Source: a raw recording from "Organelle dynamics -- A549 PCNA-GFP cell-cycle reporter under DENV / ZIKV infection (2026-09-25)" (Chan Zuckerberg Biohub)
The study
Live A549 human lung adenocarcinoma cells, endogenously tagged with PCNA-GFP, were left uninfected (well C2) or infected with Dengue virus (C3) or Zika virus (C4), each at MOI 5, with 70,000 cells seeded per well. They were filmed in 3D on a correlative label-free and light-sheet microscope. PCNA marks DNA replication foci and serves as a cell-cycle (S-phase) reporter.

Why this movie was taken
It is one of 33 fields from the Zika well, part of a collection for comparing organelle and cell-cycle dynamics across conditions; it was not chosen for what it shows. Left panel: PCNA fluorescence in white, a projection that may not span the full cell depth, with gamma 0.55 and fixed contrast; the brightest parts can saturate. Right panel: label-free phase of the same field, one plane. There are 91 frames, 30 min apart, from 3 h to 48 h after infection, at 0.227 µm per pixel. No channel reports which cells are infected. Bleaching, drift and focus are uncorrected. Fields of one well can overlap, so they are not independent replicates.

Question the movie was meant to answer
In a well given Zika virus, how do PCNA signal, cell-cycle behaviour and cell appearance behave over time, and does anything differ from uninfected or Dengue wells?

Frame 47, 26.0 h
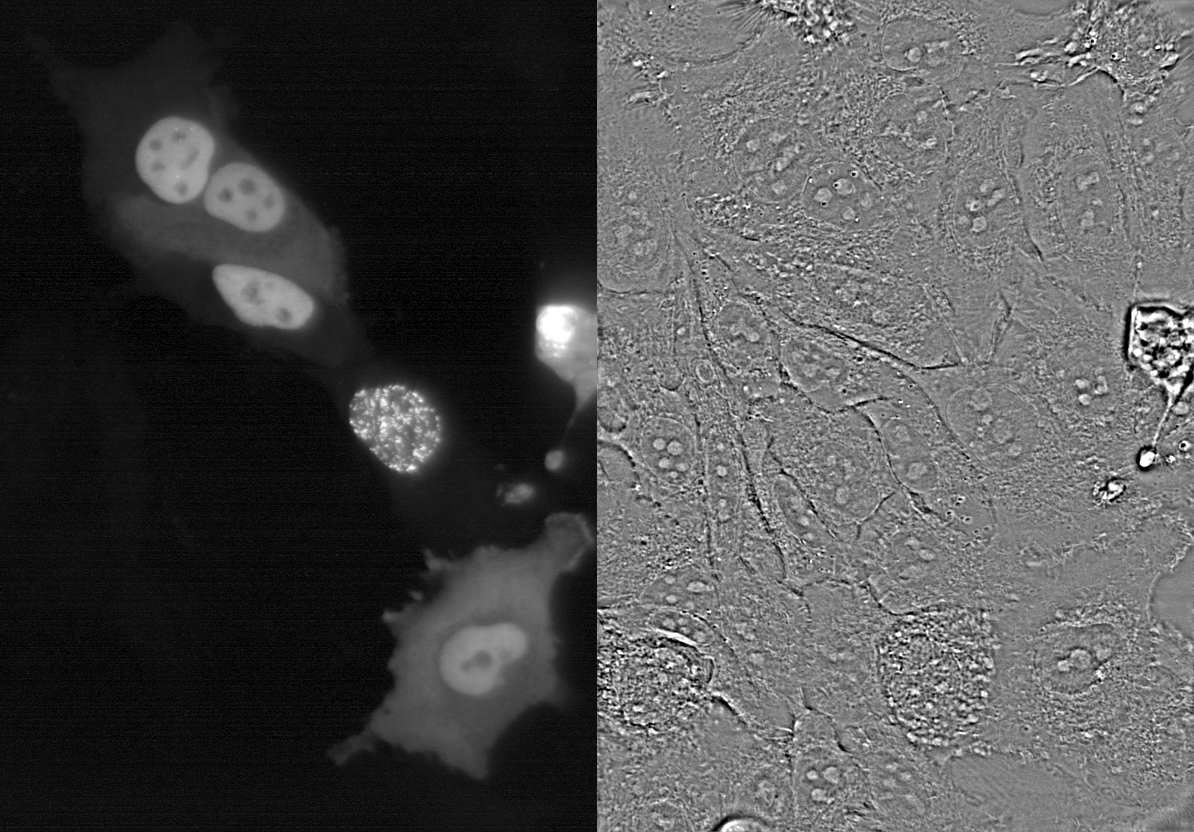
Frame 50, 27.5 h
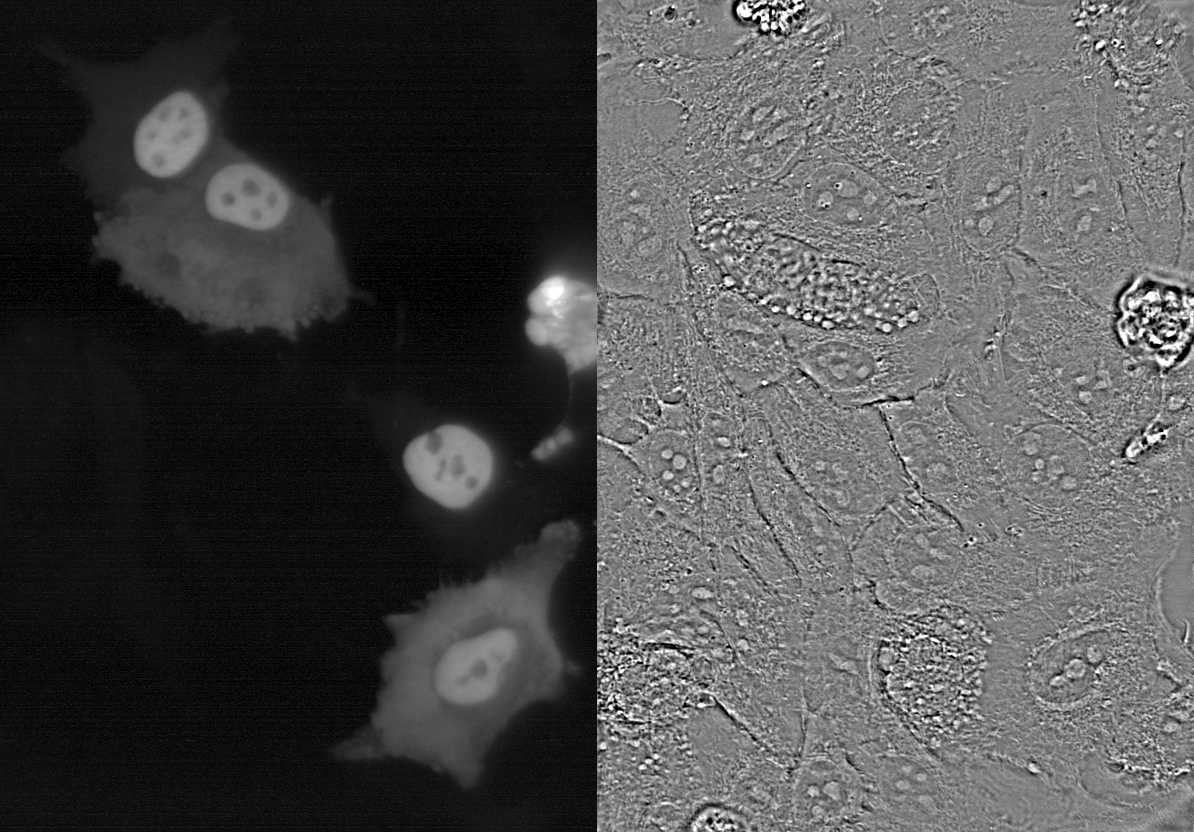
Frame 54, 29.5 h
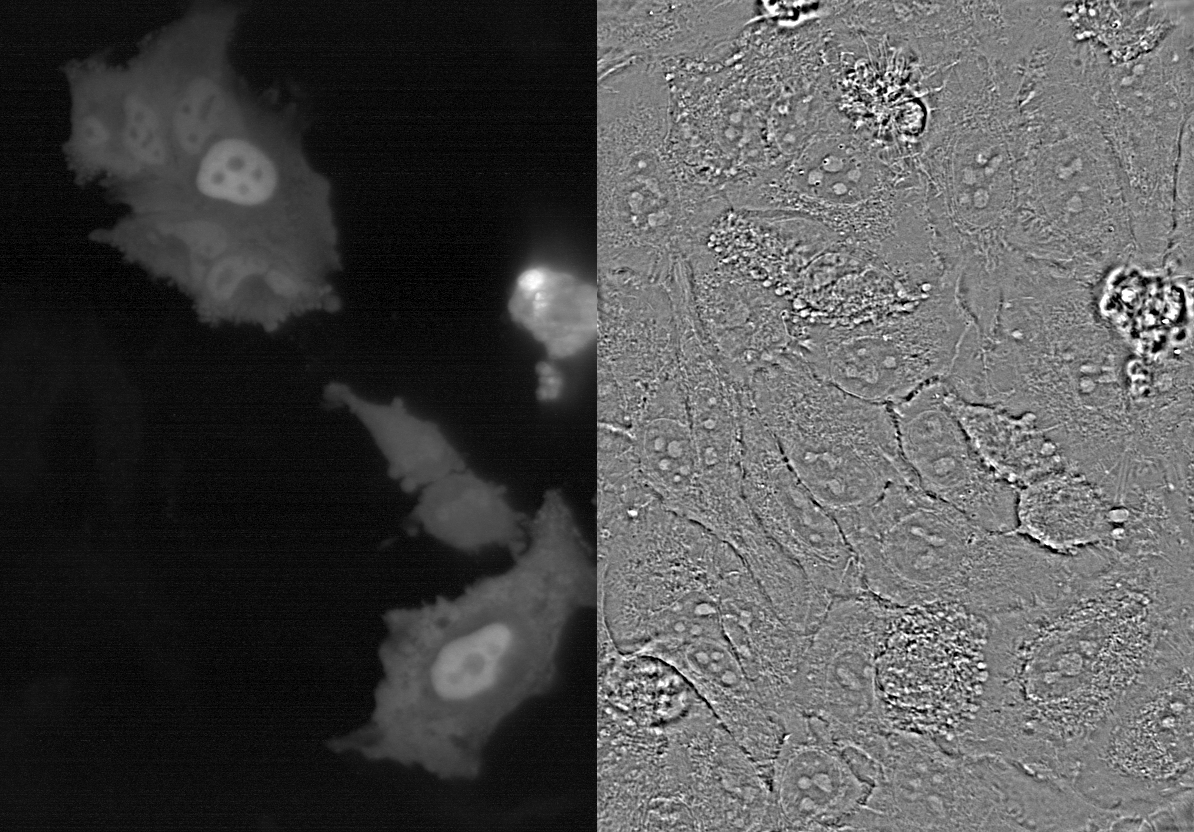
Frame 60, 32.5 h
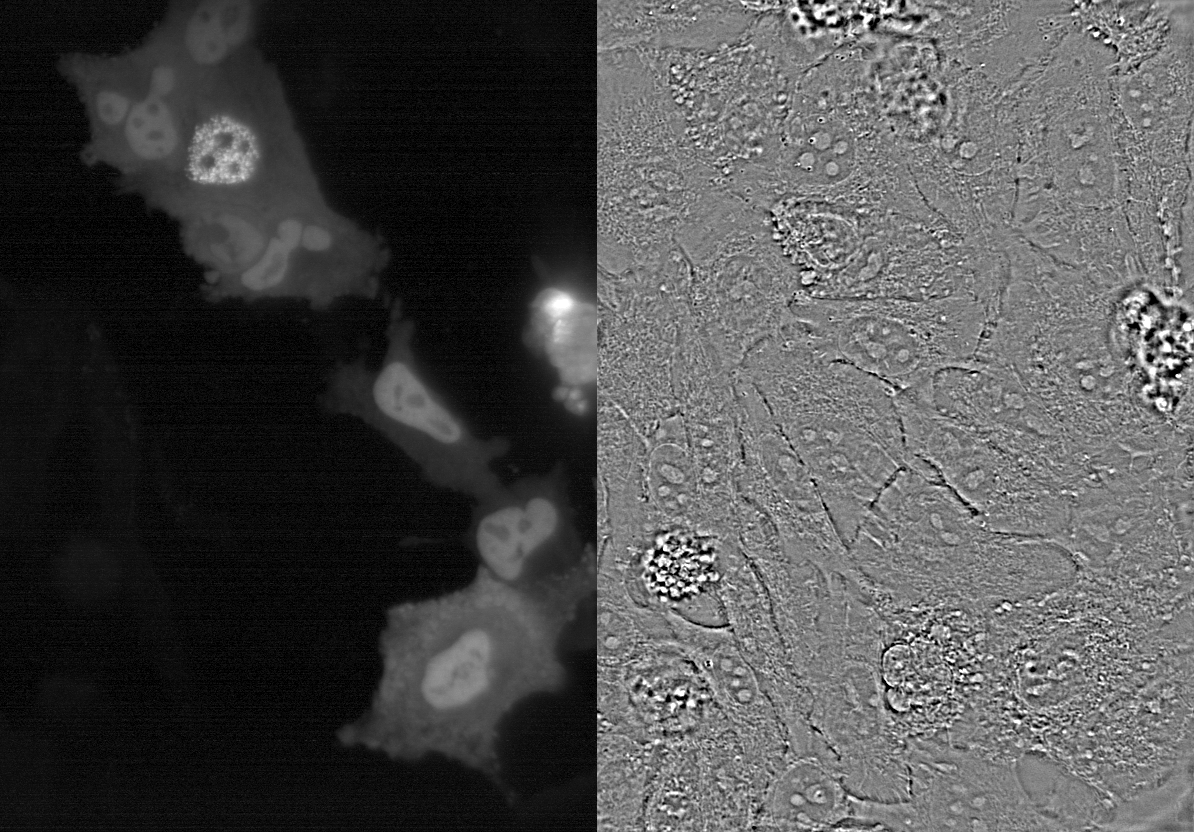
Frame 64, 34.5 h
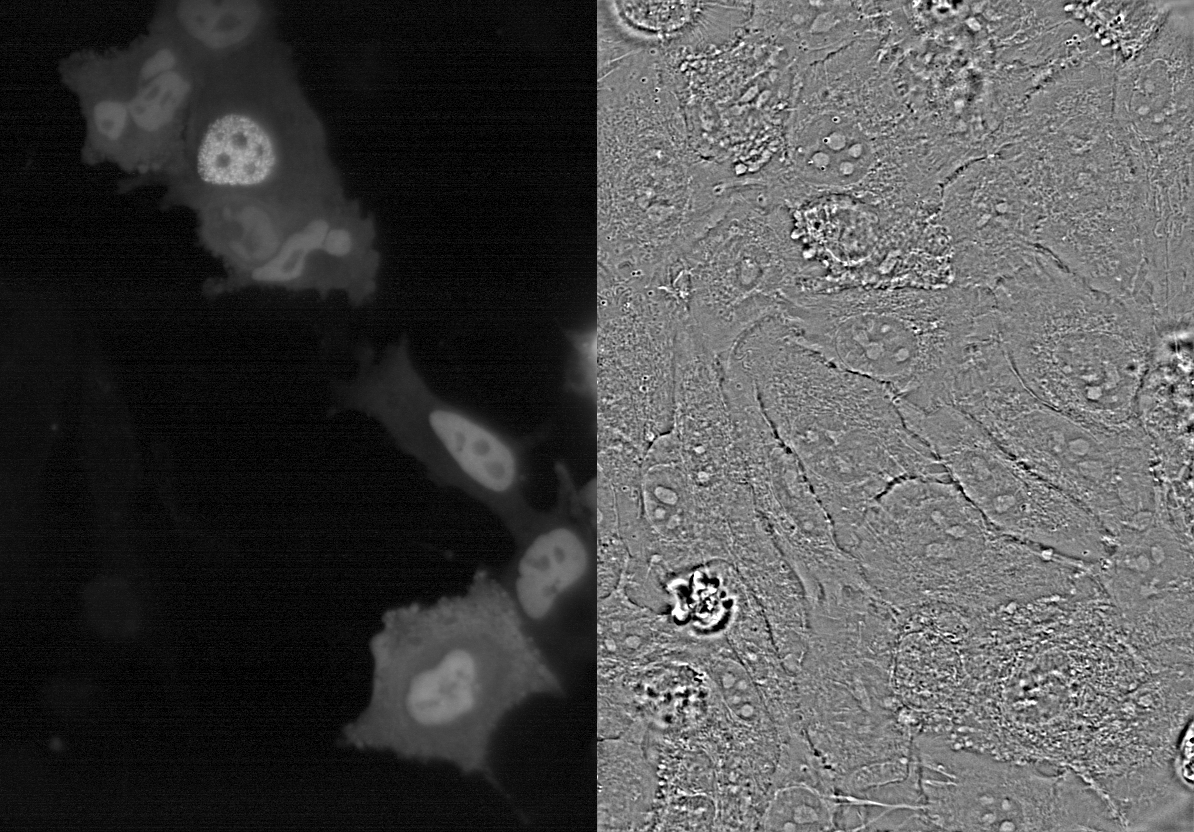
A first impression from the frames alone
Nuclei re-form after mitosis as curved, ring-like and serpentine bodies around GFP-poor hollows, and both sisters later die. Seen: the mother had one compact nucleus with small notches before mitosis. From 28 h one daughter's nucleus curves around a GFP-poor hollow and the other is ring-like or serpentine with extra lobes. The shapes persist until death at about 35 h and 39.5 h, while the cells look vesicle-packed in phase. Known: flaviviruses gather ER into perinuclear replication compartments that can indent nuclei. Guess: an ER or viral mass already present at 26.5 h was carried through mitosis and physically blocked normal envelope closure, so the defect appears only when the nucleus is rebuilt. Missegregated chromosomes, faulty reassembly, or large nucleoli mistaken for hollows are alternatives. Lobed nuclei also occur in uninfected cells; it is the bending around hollows in both sisters that deserves a second look.

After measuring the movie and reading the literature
One Zika-well division gives two misshapen nuclei
In a dish given Zika virus, one dividing cell produced two daughters whose nuclei re-formed in lobes curved beside dim pockets and which both died within about 13 hours, but this clear pattern came from one division only, its cause was not tested, and the apparent ring is best read as a nucleus around an elongated nucleolus.

The tests that would settle this could not be run: there is no marker of infection, ER, viral RNA, lamina or DNA, no raw stack, and no blinded count over the wells. The one automated comparison of perinuclear dimming did not separate Zika from uninfected cells. The cause is therefore untested.

What is seen is one division. A compact nucleus at frames 44-47 enters mitosis at frame 48. Its two daughters (2 of 2) rebuild lobed nuclei within about an hour: one curves round a GFP-poor patch, the other becomes serpentine and arches over a second patch. They shrink and round at about 35-36 h and 39.5-40 h.

The 'ring' is not a hollow of cytoplasm. Its slit keeps 70-79% of nuclear GFP over a phase-bright body in 15 of 15 measurable frames, significantly in 10, like the neighbour's nucleoli. The patches in the concavities do open to cytoplasm, but are only 11-32% dimmer than one nearby reference.

The pattern is rare. It was clear in 2 of 15 Zika-well daughters examined, both from one mother, and in 0 of 13 uninfected daughters; such counts cannot show a Zika effect. Loose lobing occurs in every well, including an uninfected four-way division and this same lineage at 5.5 h. Field 0092 has the nearest second case. In field 0232 the nucleus was smooth after division and bent later.

Inheritance of a viral mass that blocks nuclear closure remains possible but weak. The left patch is present within an hour of division. Against it, phase shows no mass in the mother, and the right patch deepens after the nucleus has re-formed.

Could the data handling produce it? The movie is smooth and unspliced, and the shape persists over about 20 frames while the cell moves, so averaging or excerpting does not explain it. The projection could: it may join or separate lobes lying at different depths, lay a neighbour's or sister's GFP over these cells, make thin cytoplasm look like a pocket, and omit part of the depth. I undid the gamma before measuring. The lobed outline is probably real; the depth and content of the patches are not established.

Nearest known work opened is PMC8699624, where Zika's ER compartment makes nuclei bean-shaped; PMC5180086 reports abnormal mitoses and progeny death in infected neural progenitors. What is left as new is a single tracked division with unidentified patches. I rate it a modest new case of a known kind.

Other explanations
Segregation error or lobed reassembly alone, with dim patches being ordinary centrosome, Golgi or organelle zones or thin cytoplasm (about 33%). For: uninfected lobing, early lobing in this lineage, no separation in a check. Against: no large concavity centred on a dim patch in 13 uninfected daughters, a sample too small to exclude it.
Pre-existing viral/ER mass carried through mitosis blocks nuclear closure (about 10%). For: the left patch is visible at frame 50, within 1 h of division; a patch also appears soon after division in C4_0092. Against: nothing seen in the mother in phase at frames 44-47, right patch later, smooth early daughter in C4_0232. GFP in the mother cannot test it.
Early dying (about 7%). For: both die, and the granular phase appearance starts at frame 50. Against: shapes appear within about 1 h of division, many hours before rounding.
Nucleolus mistaken for hollow: accepted for the ring slit, not for the left notch and right arch, which open to cytoplasm.

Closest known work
Nearest opened: PMC8699624. ZIKV gathers ER into a large compartment beside the nucleus, around the centrosome, and the nucleus is typically distorted into a concave bean shape; DENV similar but slower. Same: concave nucleus beside a perinuclear body at about 24 h or later. Differs: SNB19 cells with labelled ER, and the few infected mitoses they saw appeared normal. Left as new: only a single tracked division in which both daughters' nuclei are curved beside dim patches from soon after mitosis, with the patches unidentified.
PMC5180086 (opened): live H2B imaging of ZIKV-infected neural progenitors; lagging chromosomes, micronuclei, multipolar division and death of progeny, more often than mock. Same: abnormal division and daughter death. Differs: cell type; no bending round a compartment in the passages read.
PMC10754076 (opened): live formation of perinuclear ER replication compartments, 50-300 square micrometres; nothing on mitotic inheritance in the passages read.
PMC9066052 (abstract opening only): ER ensheathing of misaligned chromosomes promotes missegregation, no virus.
PMC9093132 (abstract opening only): ZIKV mitotic catastrophe in neural progenitors.

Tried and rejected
Whole-movie segmentation: masks merged neighbours and cut S-phase nuclei; values not used. Targeted solidity: went partly against the reading. The serpentine right sister scores 0.89 (its mask lost a lobe), the left 0.76 (mask includes the sister), while uninfected C2_0295 masks reach 0.67-0.96, several of them merged or cut. Automated patch measure went against: depleted area 13 and 50 square micrometres for the two sisters, but up to 99 and 53 in uninfected and 35-42 in Dengue; 2nd percentile/median 0.54-0.84 Zika, 0.47-0.79 uninfected. It picks up cell edges and overlaps, so it neither supports nor excludes the patches. ROI ratios for frame 67, the boomerang and Dengue (3.65, 1.81, 1.78): I take the reference point to have missed the cell cytoplasm, and discard them, so patch depletion is unmeasured there. Mass in the mother: not seen in phase, not testable in GFP. Needed and not possible here: ER/dsRNA/lamin/DNA labels, infection status, raw 3D stack, blinded counts over all 33 fields per well. Not opened because of the five-movie limit: C4_0030, C4_0253, C2_0080.

